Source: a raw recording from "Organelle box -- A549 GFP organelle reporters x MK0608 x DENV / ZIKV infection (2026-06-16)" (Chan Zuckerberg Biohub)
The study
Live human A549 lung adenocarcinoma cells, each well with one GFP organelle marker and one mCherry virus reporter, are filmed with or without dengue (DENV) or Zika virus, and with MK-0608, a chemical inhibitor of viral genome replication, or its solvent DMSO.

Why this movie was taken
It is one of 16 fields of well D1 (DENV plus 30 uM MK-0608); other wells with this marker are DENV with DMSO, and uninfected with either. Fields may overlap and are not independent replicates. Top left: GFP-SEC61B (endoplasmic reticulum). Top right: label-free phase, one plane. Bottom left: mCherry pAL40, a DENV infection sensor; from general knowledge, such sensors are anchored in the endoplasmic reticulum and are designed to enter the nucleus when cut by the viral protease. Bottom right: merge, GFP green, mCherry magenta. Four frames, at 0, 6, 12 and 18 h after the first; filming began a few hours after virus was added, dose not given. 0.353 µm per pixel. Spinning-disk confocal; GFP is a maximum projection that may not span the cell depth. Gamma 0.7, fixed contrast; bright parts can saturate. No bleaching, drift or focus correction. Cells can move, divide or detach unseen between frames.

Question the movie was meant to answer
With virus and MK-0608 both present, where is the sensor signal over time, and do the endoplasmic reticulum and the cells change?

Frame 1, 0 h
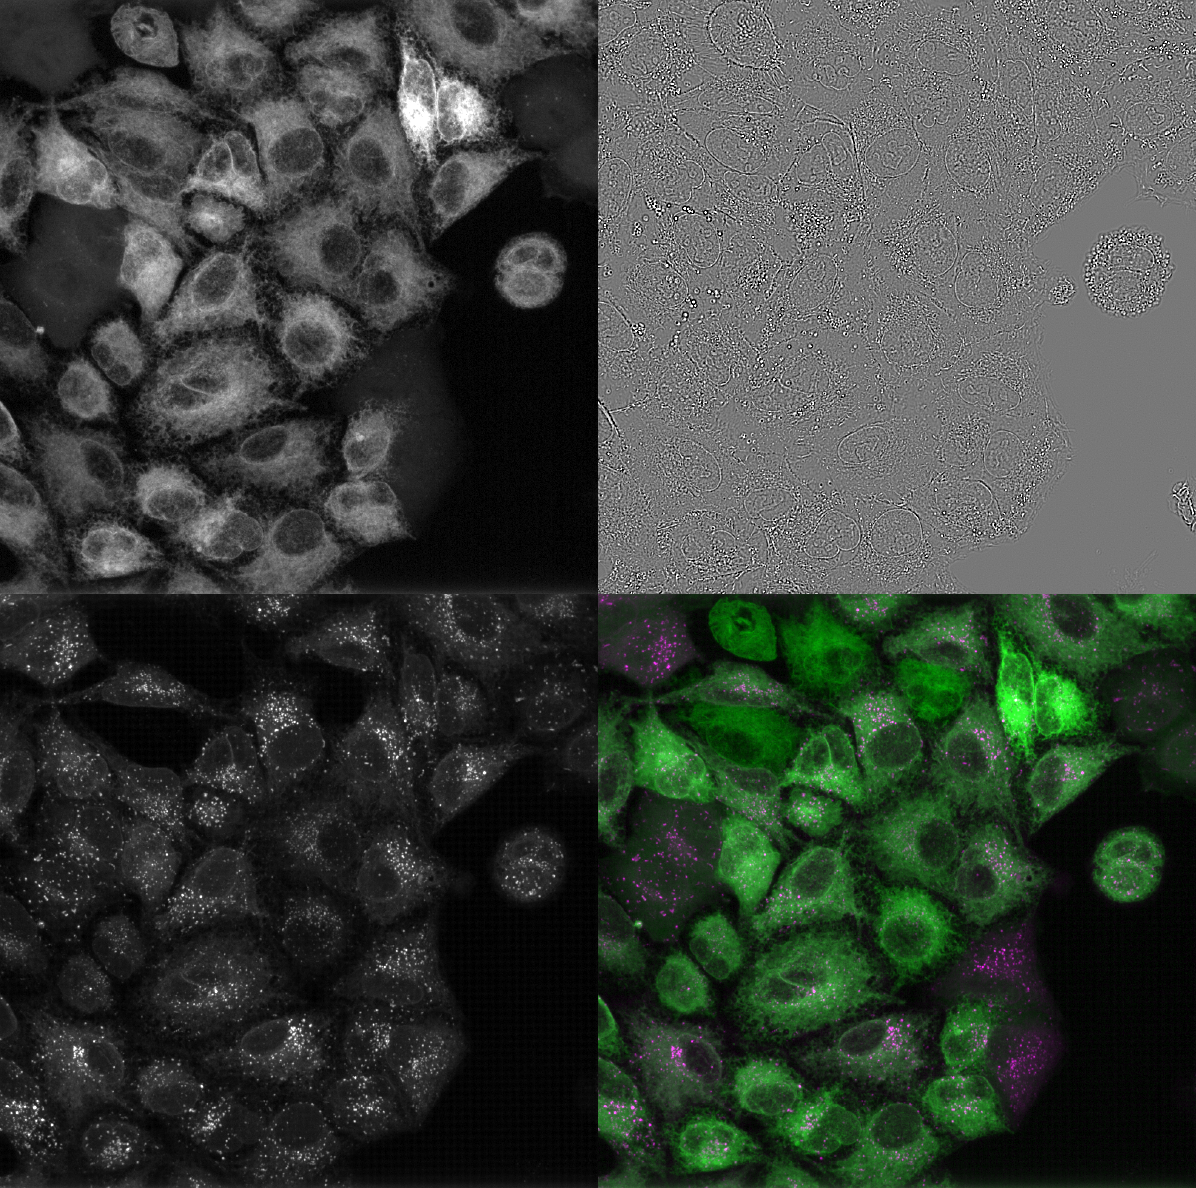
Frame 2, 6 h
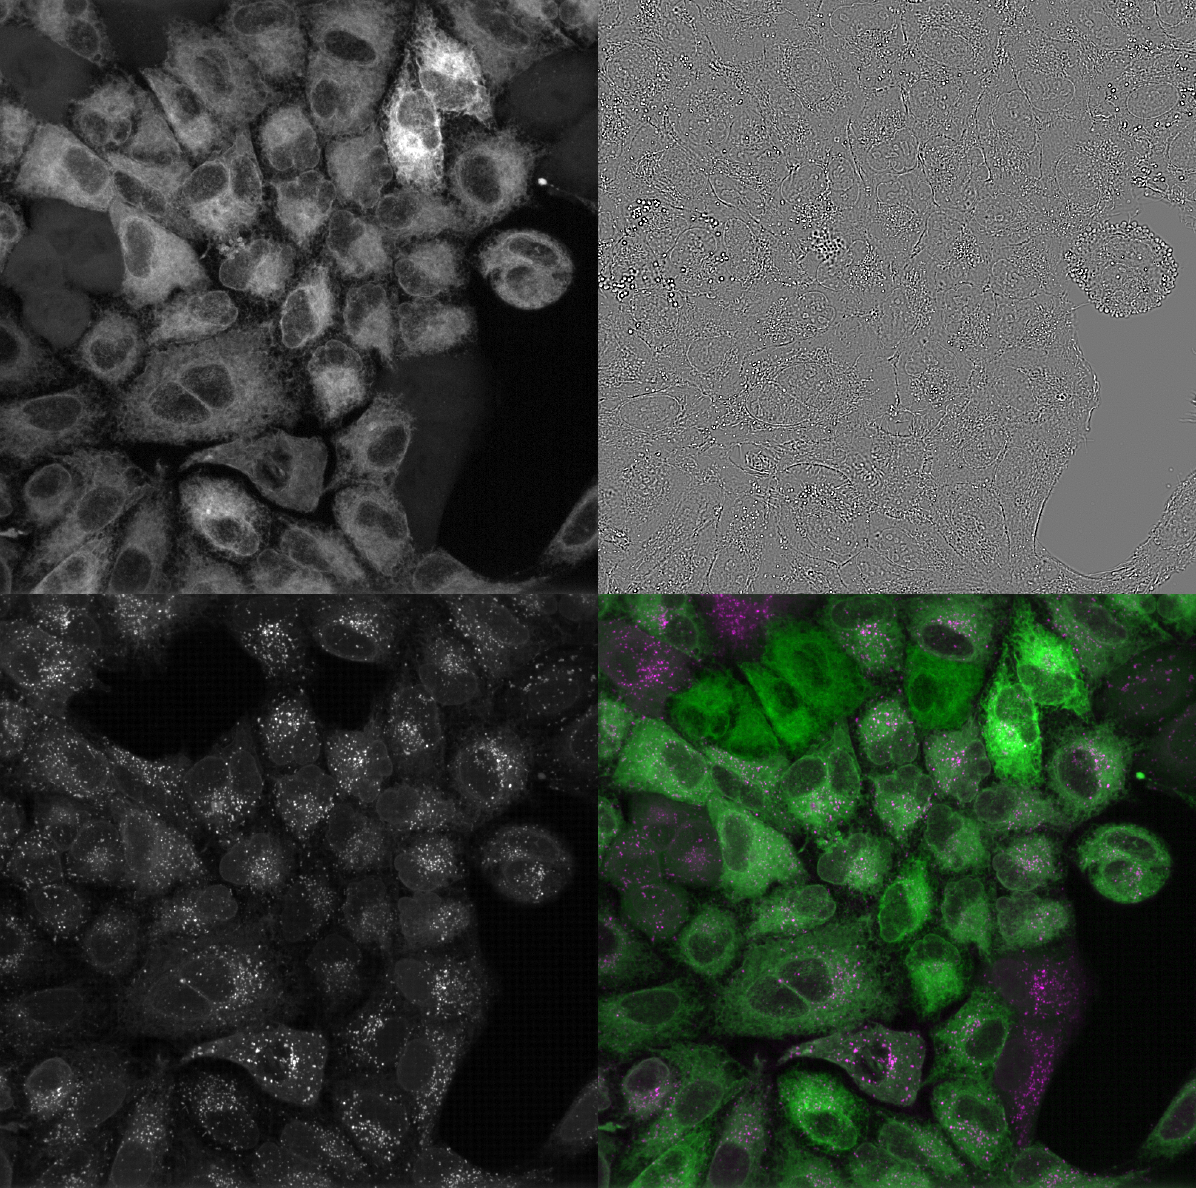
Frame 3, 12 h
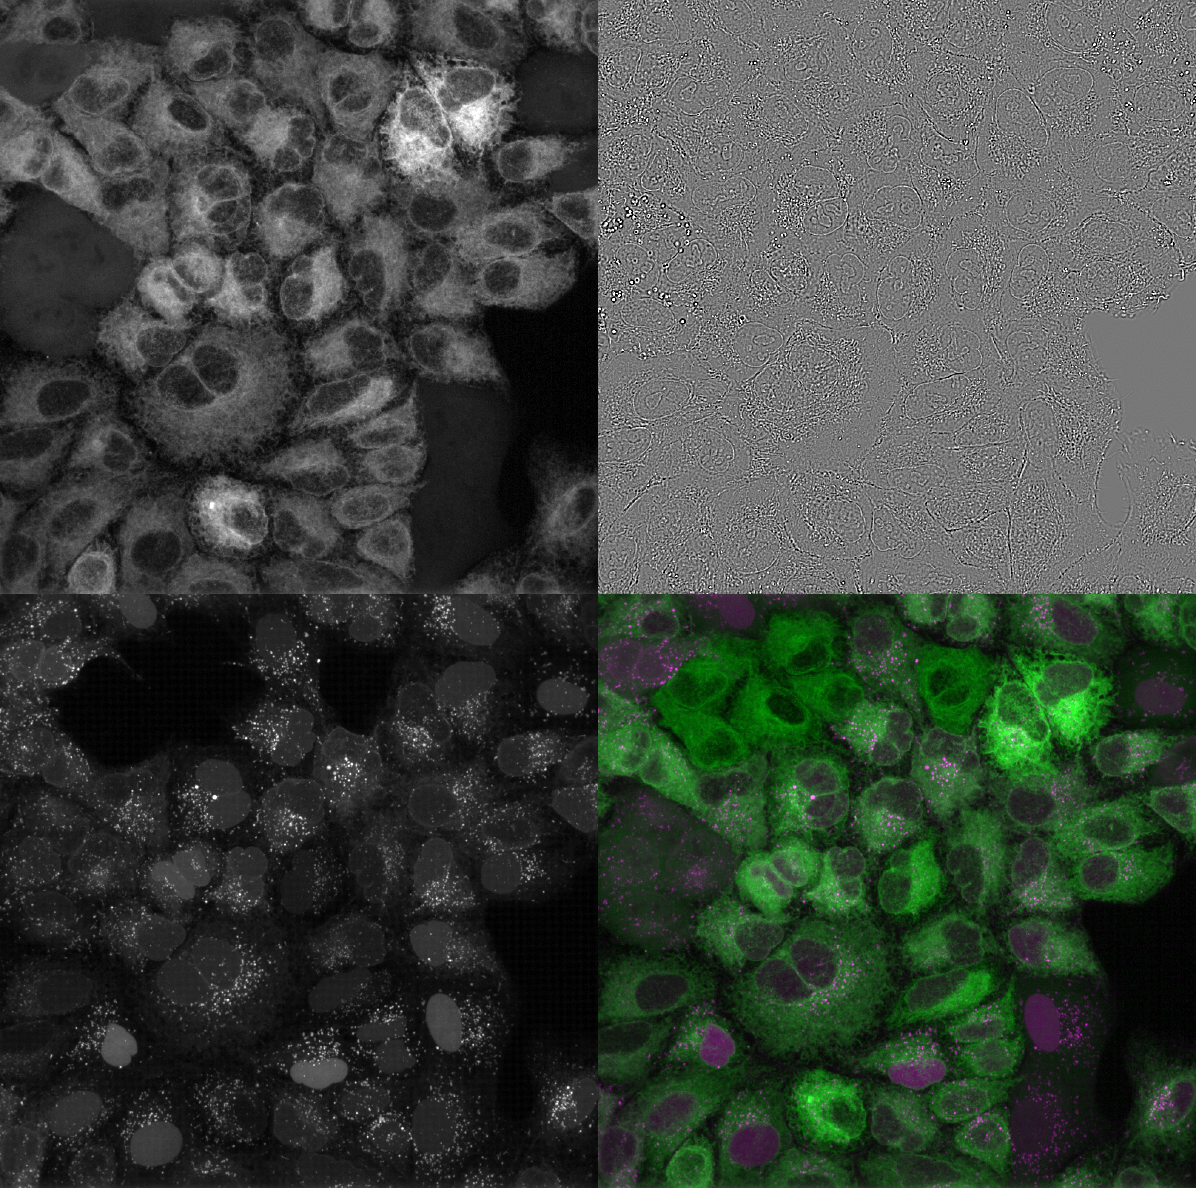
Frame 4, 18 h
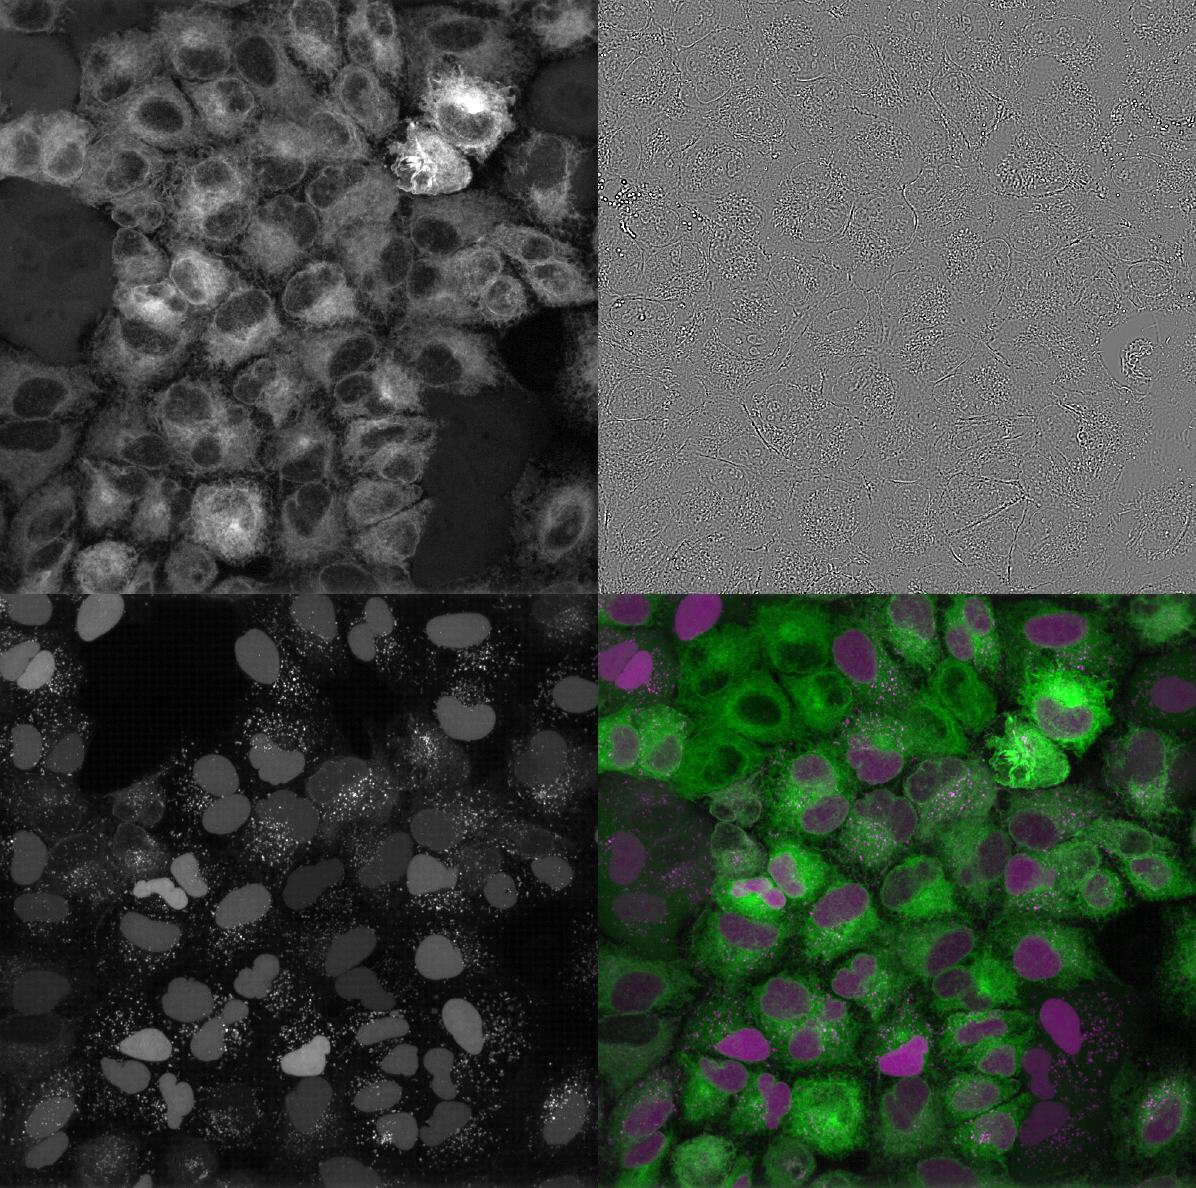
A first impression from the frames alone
Some of the earliest and strongest sensor responders sit where cells had just been, or seem to have been, in mitosis. Seen: a cell with strong puncta at 0 h is followed, at almost the same place, by the angular, probably mitotic cell at 6 h (no rimmed nucleus, cleared zone crossed by a bar). One of the brightest sensor nuclei lies there at 12 and 18 h. The two rounded, facing cells that are probably daughters are also among the roughly six strong nuclei at 12 h. Known: the nuclear envelope breaks down in mitosis and re-forms. Inference: division could speed entry of cut sensor, stimulate viral translation, or expose ER-held sensor to cutting. Identity across six-hour gaps is not proven, and chance is possible because many cells divided.

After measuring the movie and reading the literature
Too few divisions to link to sensor timing
One cell caught dividing was followed near the same spot by the brightest virus-sensor nucleus, but across four infected films only about three of six division events were followed by bright nuclei, and cells that seemed undivided also lit up early, so a role for division is not shown.

The test the claim needs, sensor onset aligned to mitosis in tracked cells, cannot be run on four frames 6 h apart. What follows is a count of few, hand-placed cases.

The starting sight is real. At 6 h one cell has lost its nuclear rim and shows a bar across a cleared zone, very probably mitosis. At 12 h a nucleus 16 µm away reads 0.226, the brightest segmented in the field, and 0.429 at 18 h. No equally bright sister lies beside it; the only match is about 70 µm away with its own likely predecessor. So identity is uncertain. Of the five 12 h nuclei I measured above 0.15, one sits where mitosis was seen, two are a facing pair with no division seen, and two seem undivided.

Across four infected films, three of six candidate division events were followed by bright nuclei. Bright: the main event; a D1_7 cell dividing at 0 h (candidate daughters 0.229, 0.333 at 12 h); and a D1_12 pair at 18 h (0.317, 0.337). Not bright: a D1_7 pair from 6 h, ordinary at 12 h (0.092, 0.118) and ordinary or slightly high at 18 h (0.244, 0.184); a C1_0 pair from 6 h (0.100, 0.106); and a C1_0 pair from 12 h (0.136, 0.151 at 18 h, ten nearby nuclei 0.148-0.345). Only the D1_7 6 h pair is followed with fair confidence.

Three cells that seem undivided also rose: GFP-negative cells reaching 0.161 (main) and 0.293 (D1_7) at 12 h, and a D1_7 binucleate cell at 0.136. The main binucleate cell stayed at 0.073, so undivided cells vary too. Division thus seems unnecessary for early signal, in these cells, and its effect is unproven.

Sensor abundance is a possible alternative. At 0 h the parent's spot ranked at the 99th percentile and the left cell's at 99.9th. But box means and diffuse levels overlap those of the slow binucleate cell, so this is weak.

In two uninfected films no solid sensor nuclei were seen, although hand readings in rounded pairs reached 0.09-0.17, probably puncta.

Projection could matter. GFP is a maximum projection and the red channel's projection is not stated: thick, rounded or small cells can look brighter, and puncta can overlie nuclei. It would not create the smooth nuclear fill, but it could alter ranks. The 6 h excerpting can create false lineages.

The nearest paper opened, PMC9640912, times a dengue-cut nuclear reporter per cell; the passages read do not link it to division. I judge coincidence most likely (about 60%), with a division effect possible but unshown.

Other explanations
1. Mitosis speeds nuclear entry of cut sensor through the opened envelope: about 8%. For: diffuse sensor in the main mitotic cell; 3 of 6 events bright. Against: 3 of 6 not bright; three seemingly undivided cells did as well without it. Entry of cut, import-competent sensor without mitosis is established knowledge.

2. Division or cell-cycle stage raises viral translation or cutting: about 7%. Same evidence; no viral protein or cell-cycle marker here.

3. Sensor-rich cells give brighter nuclei, whether or not they divide: about 15% as the main cause; two 0 h spots rank very high, but the slow binucleate cell has a similar mean.

4. Division delays or dilutes the signal: about 5%; both C1_0 pairs are low, others are not.

5. Other causes: about 5%.

Cross-cutting: wrong identity of the main bright nucleus, about 30%, compatible with any of these. For: no bright sister nearby, crowded sheet, 6 h gap. Against: 16 µm distance, similarly low GFP and rich puncta.

Small nuclei concentrating sensor: no area-intensity correlation among segmented nuclei in this field (rho 0.11, p 0.63 at 12 h; rho 0.19, p 0.23 at 18 h).

Division alone, without virus: not supported by the two uninfected movies by eye. Against that, hand readings in rounded uninfected pairs reached 0.09-0.17 (B1 6 h 0.174, 0.136; A1 18 h 0.121, 0.087), overlapping some infected values; puncta over thick cells are the likely but untested reason.

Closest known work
Nearest opened: PMC9640912 (passages only). Same: a reporter cut by the dengue protease moves into the nucleus in infected and not mock cells, with onset timed per cell (HPI50, n=23, every 20 min). Differs: another reporter, U2OS cells, no MK-0608; the passages returned did not link onset to division. Left as new: only an untested possible link to mitosis, not a finding.

Search openings only, not opened: PMC5697845 (NS3-cleaved NLS-Cre sensor; no mitosis in the opening). PMC10127671 (hepatitis B core relocation enabled by cell division, nucleus to cytoplasm). PMC3715512 (influenza preferentially infects G1 cells).

No paper linking a flavivirus protease sensor's nuclear entry to mitosis was found in seven searches.

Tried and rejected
Onset versus mitosis in tracked cells: cannot be run (four frames, 6 h apart). Counting the fraction of cells that divided: not done, so no chance probability is measured; the binomial values in a check (0.32-0.68 for assumed fractions 0.4-0.6) only illustrate.
Automatic nuclear segmentation: usable for bright nuclei at 12-18 h, incomplete there, false positives before onset and in controls.
Sister of the main mitotic cell: not found. D1_12 6 h mitosis: candidate daughters ambiguous, not scored. D1_7 12 h mitoses: not followed; one of those regions has almost no sensor (0.004).
One B1 reading of 0.255 is probably puncta and is not relied on.
The first draft called post-mitotic pairs "lagging" and left out the bright D1_12 pair from the count; corrected here.

